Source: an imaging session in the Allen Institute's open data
# Strong gratings quieten most inhibitory neurons in upper visual cortex, and at times set them beating near 5 Hz

A strong visual pattern is usually expected to recruit inhibition in the cortex. In this mouse it mostly did the reverse. Of 663 inhibitory neurons in primary visual cortex, 77% were less active during high-contrast drifting stripes than during a plain grey screen, and only 9% were more active. The quietened cells were far from idle. On about one presentation in five they pulsed together four to six times a second, at a frequency that depended on the speed of the stripes without copying it. They also shared an odd preference: diagonal stripes appeared to quieten them more than vertical or horizontal ones.

The inhibitory population therefore had two parts. A large majority moved together with the overall state of the network, while a small, driven minority said far more, cell for cell, about what was on the screen.

## The circuit and the experiment

Cortical inhibition comes from several families of neurons. Parvalbumin cells inhibit the cell bodies of excitatory neurons, and somatostatin cells inhibit their dendrites. VIP cells mainly inhibit other inhibitory cells, and layer 1 holds further types, including neurogliaform cells. Earlier work found that responsive parvalbumin and somatostatin cells are almost always excited by gratings, that VIP and Lamp5 cells (the neurogliaform family) are mixed, and that Sncg cells are suppressed (Bugeon et al., 2022). Here one genetic label put the calcium indicator jGCaMP8s into inhibitory neurons in general, so no cell's family is known.

The animal was a five-month-old male from a learning study, but this hour involved no task. Eight planes, each 400 µm square, were imaged 9.5 times a second at depths from 40 to 305 µm, from layer 1 to about the base of layer 2/3. The mouse watched 1,091 gratings, each lasting 2 s and followed by 1 s of grey. They drifted in eight directions and varied either in contrast (5 to 80%, at 1 Hz) or in drift rate (1 to 15 Hz, at 80%). Twenty-nine slots were left blank, and six minutes of grey divided the session in half. The mouse fidgeted on its wheel but never ran.

Activity is given as ΔF/F, the percentage by which a cell's fluorescence exceeds its own baseline. Logged stimulus times were shifted by 20 s to match the responses, and the grating labels were reconstructed from the standard protocol and checked against the responses where possible. All measurements come from this one session. Shading and error bars in the figures show standard errors unless stated otherwise.

## Suppression is the usual response

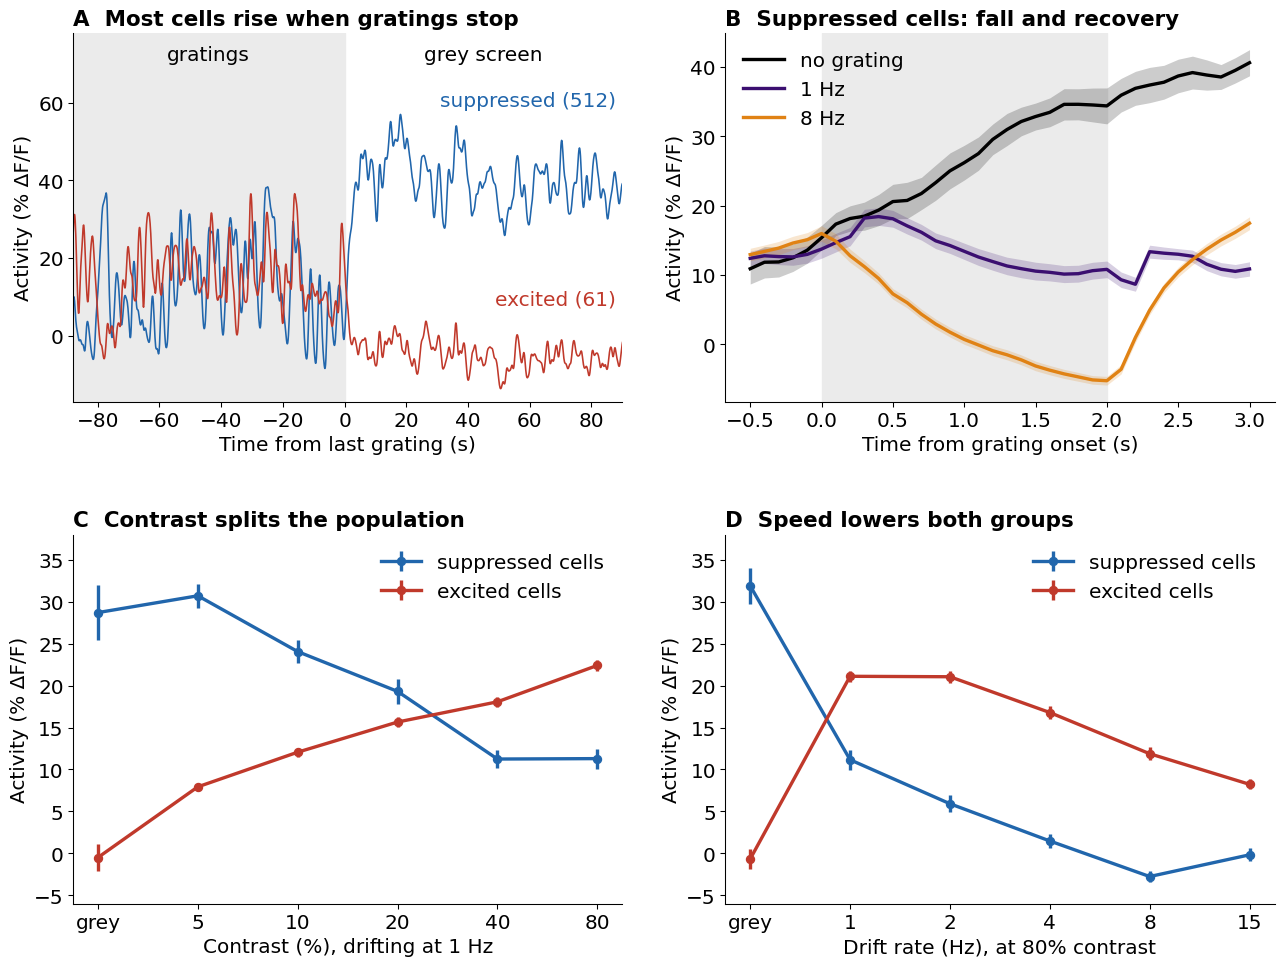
**1. Strong gratings turn down three cells in four.** In the last second of an 80% grating, with all drift rates pooled, 512 cells were significantly less active than in blank slots, and 61 were more active. I call these the suppressed and the excited cells. Suppressed cells made up 70 to 83% of every plane. When the gratings stopped, the two groups parted within seconds (panel A).

Suppression grew with contrast (panel C). The suppressed cells averaged 29% ΔF/F on grey, 31% at the faintest contrast and 11% at the two highest. Faint gratings actually excited more cells than they suppressed, 20% against 4%. Speed deepened the effect (panel D): the suppressed cells fell from 32% on grey to 11% at 1 Hz and to 3% below baseline at 8 Hz. A 1 Hz grating suppressed 63% of all cells, and an 8 Hz grating 83%.

Over 99% of the cells suppressed in the first half of the session kept that sign in the second. With the mouse motionless, 69% of all cells still qualified. So did 59% after the glow of the surrounding processes, the neuropil, was subtracted in full. Suppression was not yet evident in the first minute, though that held only six strong gratings and the mouse was restless. During the long grey period the suppressed cells sagged from 41% to 30%, so part of the high level on grey may be an after-effect of stimulation.

VIP cells are known to respond to faint gratings and be suppressed by strong ones, while somatostatin cells do the opposite (Millman et al., 2020). But VIP cells are a minority of inhibitory neurons, so they are unlikely to account for 77% at every depth. Nor do the excited cells look like the sole source of the suppression. Their own activity fell from 21% to 12% between 1 and 8 Hz, just as suppression deepened. Across repeats of one grating the two groups did not move in opposition. They rose and fell together (correlation 0.37), though movement and shared neuropil could account for that.

A more probable mechanism is a loss of shared excitation. Mouse visual cortex behaves as an inhibition-stabilised network (Sanzeni et al., 2020), in which extra drive to inhibitory cells can lower the firing of excitatory and inhibitory cells alike. A large grating may quieten the whole local network in this way. Excitatory cells were not recorded, so this remains an inference.

**2. The deepest suppression lifts fastest.** At the end of an 8 Hz grating the suppressed cells stood at −5% ΔF/F, against about 11% after a 1 Hz grating. Within a second the order had reversed, to 16% against 11% (panel B). In the gap after the fast grating, their firing, as estimated from calcium, returned to 90% of the blank level. After the slow grating it reached only 38%. The reversal appeared in both halves of the session and when the mouse was still.

Slow gratings also ended with a characteristic ringing: a dip 0.2 s after the stripes vanished, then peaks at about 0.3 and 0.6 s. After 8 Hz gratings the cells, on average, climbed back smoothly.

Continued firing of the excited cells is unlikely to explain the lingering effect, because they fell from 21% to 3% within that second. My guess is that two processes are at work. Fast gratings may withdraw drive only while they are on the screen. Slow gratings, which drive the excited cells harder, may leave behind depressed synapses or slow inhibition that takes seconds to fade.

## A rhythm whose frequency depends on the stimulus

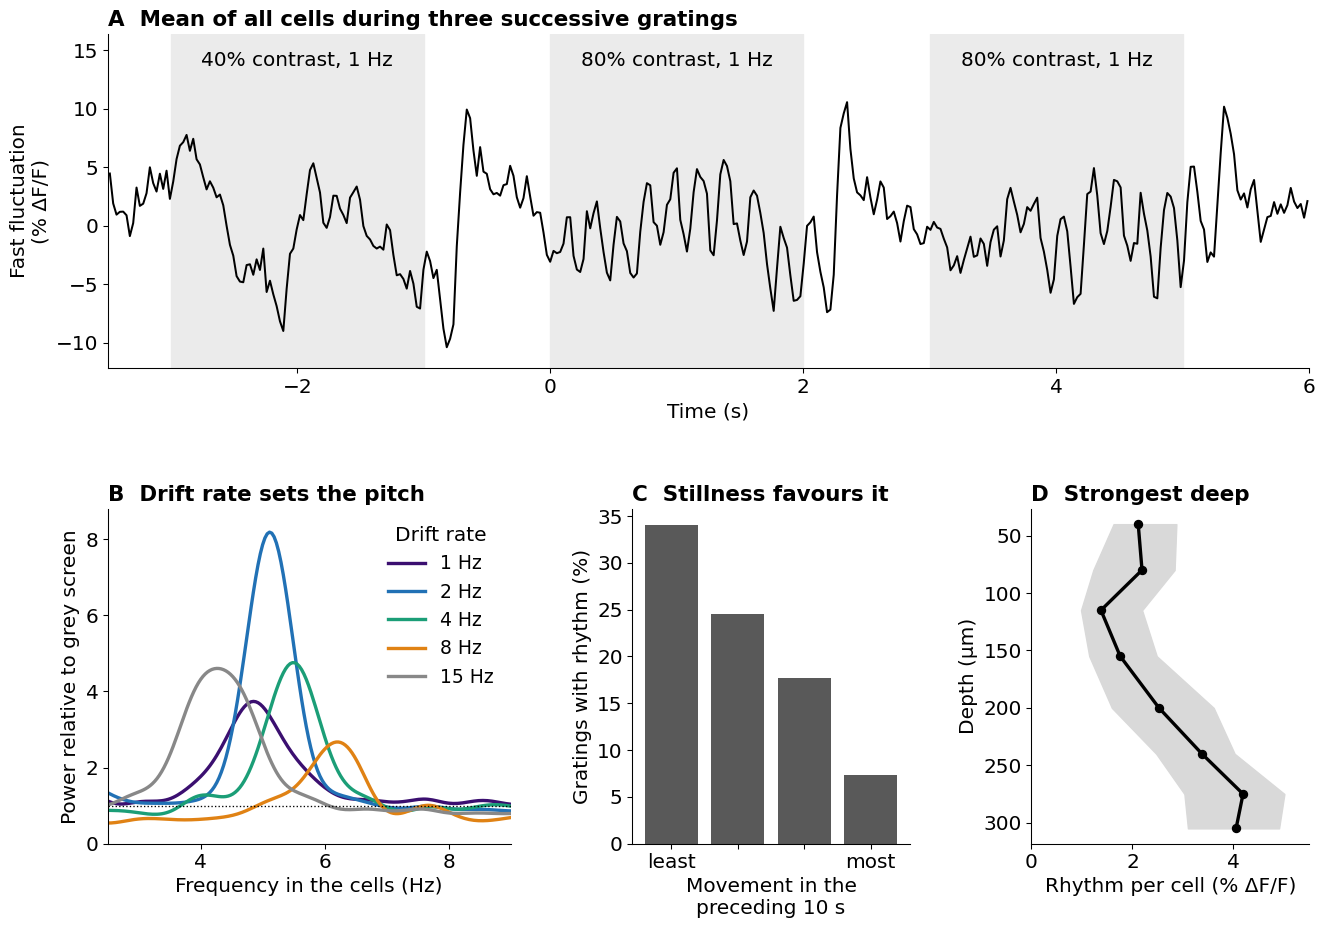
**3. Gratings can set the column beating at 4 to 6 Hz.** The planes were scanned in four staggered pairs, so together they sampled the population 38 times a second. That was enough to resolve trains of synchronous pulses (panel A shows a strong example). On 21% of gratings the rhythm was larger than in 99% of grey-screen stretches. It appeared in only one of the 29 blank slots, on 5% of the faintest gratings, and on 20 to 28% at higher contrasts. At 8 Hz drift it appeared on only about one in ten.

The rhythm favoured a quiet animal. It occurred on 34% of gratings when the preceding ten seconds fell in the stillest quarter, and on 7% when they fell in the most restless quarter (panel C).

Its frequency was the surprise (panel B). Gratings drifting at 1, 2, 4 and 8 Hz produced rhythms at 4.7, 5.1, 5.5 and 6.2 Hz. Each doubling of stimulus speed thus added about half a hertz. The two halves of the session agreed to within 0.2 Hz. At 15 Hz the trend broke, and the rhythm dropped to 4.2 Hz. An eightfold change in input rate moved the output by only about a third, so the cells were not following the passing stripes. They behaved like an oscillator with its own natural period, which the stimulus could adjust.

In all, 79% of cells were locked to the rhythm, suppressed and excited cells alike. Of those, 97% peaked within an eighth of a cycle of the population, and only one was in opposite phase. The pulses measured about 4.1% ΔF/F in the two deepest planes, 1.6% at 115 to 155 µm and 2% above that (panel D; the band covers the middle half of the cells).

Shaking of the brain is an unlikely cause. It should brighten some cells while dimming others, and it should grow with movement. The rhythm did neither. The neuropil pulsed too, and subtracting it in full halved the pulses, but 57% of cells remained significantly locked. The rhythm also does not explain the suppression, since 78% of cells were suppressed on trials without it.

Electrical recordings have shown visually evoked 3 to 5 Hz oscillations in mouse visual cortex (Einstein et al., 2017). One line of work ties them to the loop between thalamus and cortex (Nestvogel and McCormick, 2022). Another finds 5 Hz oscillations to familiar stimuli and explains them by strengthened connections within cortex (Gao et al., 2021). This is probably the same phenomenon, seen across hundreds of inhibitory cells at once. Its strength in the deep planes would fit a drive arriving from the thalamus or layer 4. I would guess that drift rate sets the steady input to that loop, and so the time it takes to recover between pulses. The session cannot locate the pacemaker.

## What the cells say about the stripes

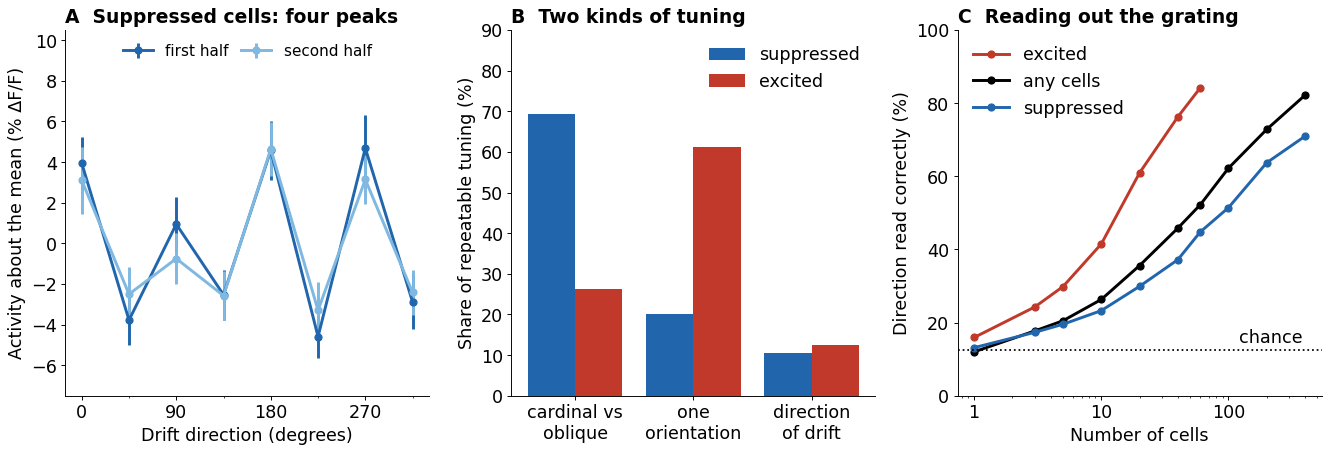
**4. The suppressed majority shares one four-peaked tuning curve.** A typical visual neuron prefers one orientation and so has two peaks around the circle of drift directions. The suppressed cells had four, one of them weak (panel A). Over all contrasts and speeds they averaged 15% ΔF/F for cardinal gratings, meaning vertical and horizontal, and 9% for obliques. Across the whole population, 85% of cells were significantly more active for cardinals and 5% for obliques. Slow gratings sent a wave across the neuropil whose heading confirmed the order of the directions, but which set is cardinal relies on the standard protocol.

This was not an average of vertical-preferring and horizontal-preferring cells. In 82% of suppressed cells, both cardinal orientations gave more activity than either oblique. The cardinal–oblique difference made up 69% of their repeatable tuning, and preference for a single orientation only 20% (panel B). In excited cells the shares were nearly reversed, at 26% and 61%.

The bias held in all four blocks of gratings and at every contrast, but faded at 15 Hz. The mouse moved no more for one set than the other, and 77% of cells showed the bias when it was motionless. The neuropil shared it, but 73% of cells kept it after full subtraction. The excited cells were on average no more active for obliques, which again argues against their imposing the pattern.

Cardinal orientations are known to be over-represented in mouse visual cortex, and many inhibitory cells pool input from excitatory neighbours with assorted preferences. Pooling would cancel the individual preferences and leave only the bias of the crowd. That is my guess at the origin of the four peaks. A contribution from the display or from eye movements cannot be excluded.

**5. Sixty-one cells tell nearly as much as the whole population.** On held-out trials at high contrast, all 663 cells together identified the direction of drift 85% of the time, where chance is 12.5%. They identified orientation 99% of the time, so nearly every error confused opposite directions. The 61 excited cells alone reached 84%. About 60% accuracy took 20 excited cells, 100 cells picked at random, or nearly 200 suppressed cells (panel C). Each suppressed cell is a poor witness, probably because they all report much the same thing. Numbers largely make up for this: without any excited cells, the rest still reached 75 to 80%.

The information increased with depth. Sixty cells gave 40% correct in layer 1 and 64% in the deepest plane. Cells that stayed excited by 8 Hz gratings were also mostly deep: 10% of cells at 200 µm and below, against 2% above. By their contrast response and depth they could be somatostatin cells, but that is a guess. Even at 5% contrast the full population gave the direction 72% of the time. Cell bodies were not the only source of this information, since at high contrast the neuropil around them gave 74% on its own.

## Movement, depth and distance

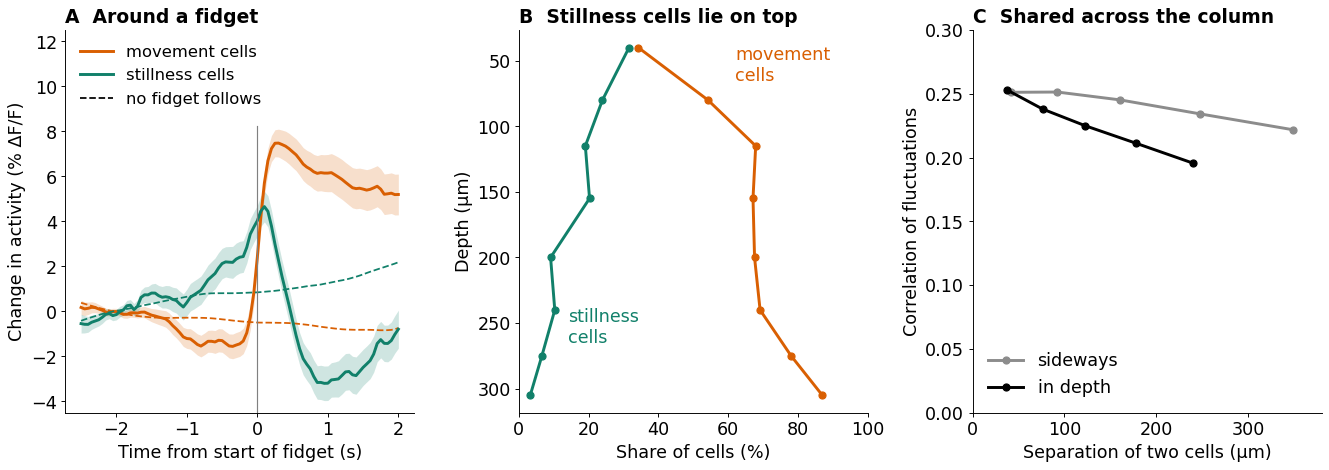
**6. Small movements divide the upper layers.** With the average visual response set aside, 66% of cells were more active when the mouse was restless, and 15% when it was still. Each cell's leaning was stable between the halves of the session (correlation 0.91). The balance changed steeply with depth (panel B). At 40 µm, movement cells and stillness cells were about equally common, at 34% and 32%. At 305 µm they made up 87% and 3%.

Across 239 fidgets that followed at least three seconds of rest, the population began to rise about 0.1 s before the wheel turned and peaked 0.2 s after. That lead is a single imaging frame and is too short to count as anticipation. The movement cells stayed up for seconds (panel A), but only when the mouse kept moving; after a lone twitch they subsided in about a second. The stillness cells showed a brief blip, mostly attributable to neuropil, and dropped below their starting level within a second.

In the second before a fidget the stillness cells ramped up and the movement cells dipped slightly. Compared with equally long rests that no fidget followed, each change was clear in only one half of the session. These cells thus gave no dependable early warning of movement.

They did report it as it happened. Ten cells predicted 23% of the variation in restlessness on held-out stretches, and the whole population predicted 47%. Movement also offset part of the visual suppression. During strong gratings the suppressed cells averaged 1% ΔF/F in the quietest quarter of trials and 12% in the most restless, still far below their level on grey.

Inhibitory subtypes are known to differ in whether arousal raises or lowers their activity. They do so even within the Lamp5 family, which is abundant in layer 1, and across subtypes the difference goes with their acetylcholine receptors (Bugeon et al., 2022). The mixed upper planes probably reflect such intermingled subtypes, perhaps pushed in opposite directions by one modulatory input.

**7. Depth separates cells slightly more than sideways distance does.** Second-by-second fluctuations not explained by the gratings were shared across the whole volume, with a mean correlation between pairs of 0.22, or 0.16 with the neuropil fully subtracted. Close pairs in neighbouring planes correlated at 0.25. This fell only to 0.23 at about 250 µm sideways, and to 0.20 over a similar distance in depth (panel C). Similarity of stimulus preferences did not fall with sideways distance at all.

Group membership mattered more than position. Pairs of suppressed cells correlated at 0.29, pairs of excited cells at 0.14, and mixed pairs at 0.07. The likely reason is that the common input is wider than the imaged field, while the mix of cell types receiving it changes from layer to layer.

## What it adds up to

In this quiet mouse, most inhibitory neurons in the upper layers behaved like gauges of one shared signal. That signal was high on grey and with movement, low during strong, fast or oblique gratings, and at times broken into pulses near 5 Hz. A minority of roughly one in ten was driven by the stripes and described them well.

The proportions should not be taken as fixed. The mouse never ran, and running is known to raise the visual responses of VIP and somatostatin cells (Millman et al., 2020). Pupil size was not available, so stillness stands in for low arousal. Cells that are active at rest are easier to find, which may favour suppressed ones. The focus also drifted by 10 to 12 µm over the hour, although interleaved stimuli and agreement between halves protect the main comparisons. The dependence of the rhythm's frequency on drift rate and the four-peaked tuning are the two results most worth seeking in other animals.

Sources: Bugeon et al., Nature 2022; Millman et al., eLife 2020; Sanzeni et al., eLife 2020; Gao et al., Journal of Neuroscience 2021. Einstein et al., Journal of Neuroscience 2017, and Nestvogel and McCormick, Neuron 2022, are cited as described in later papers.

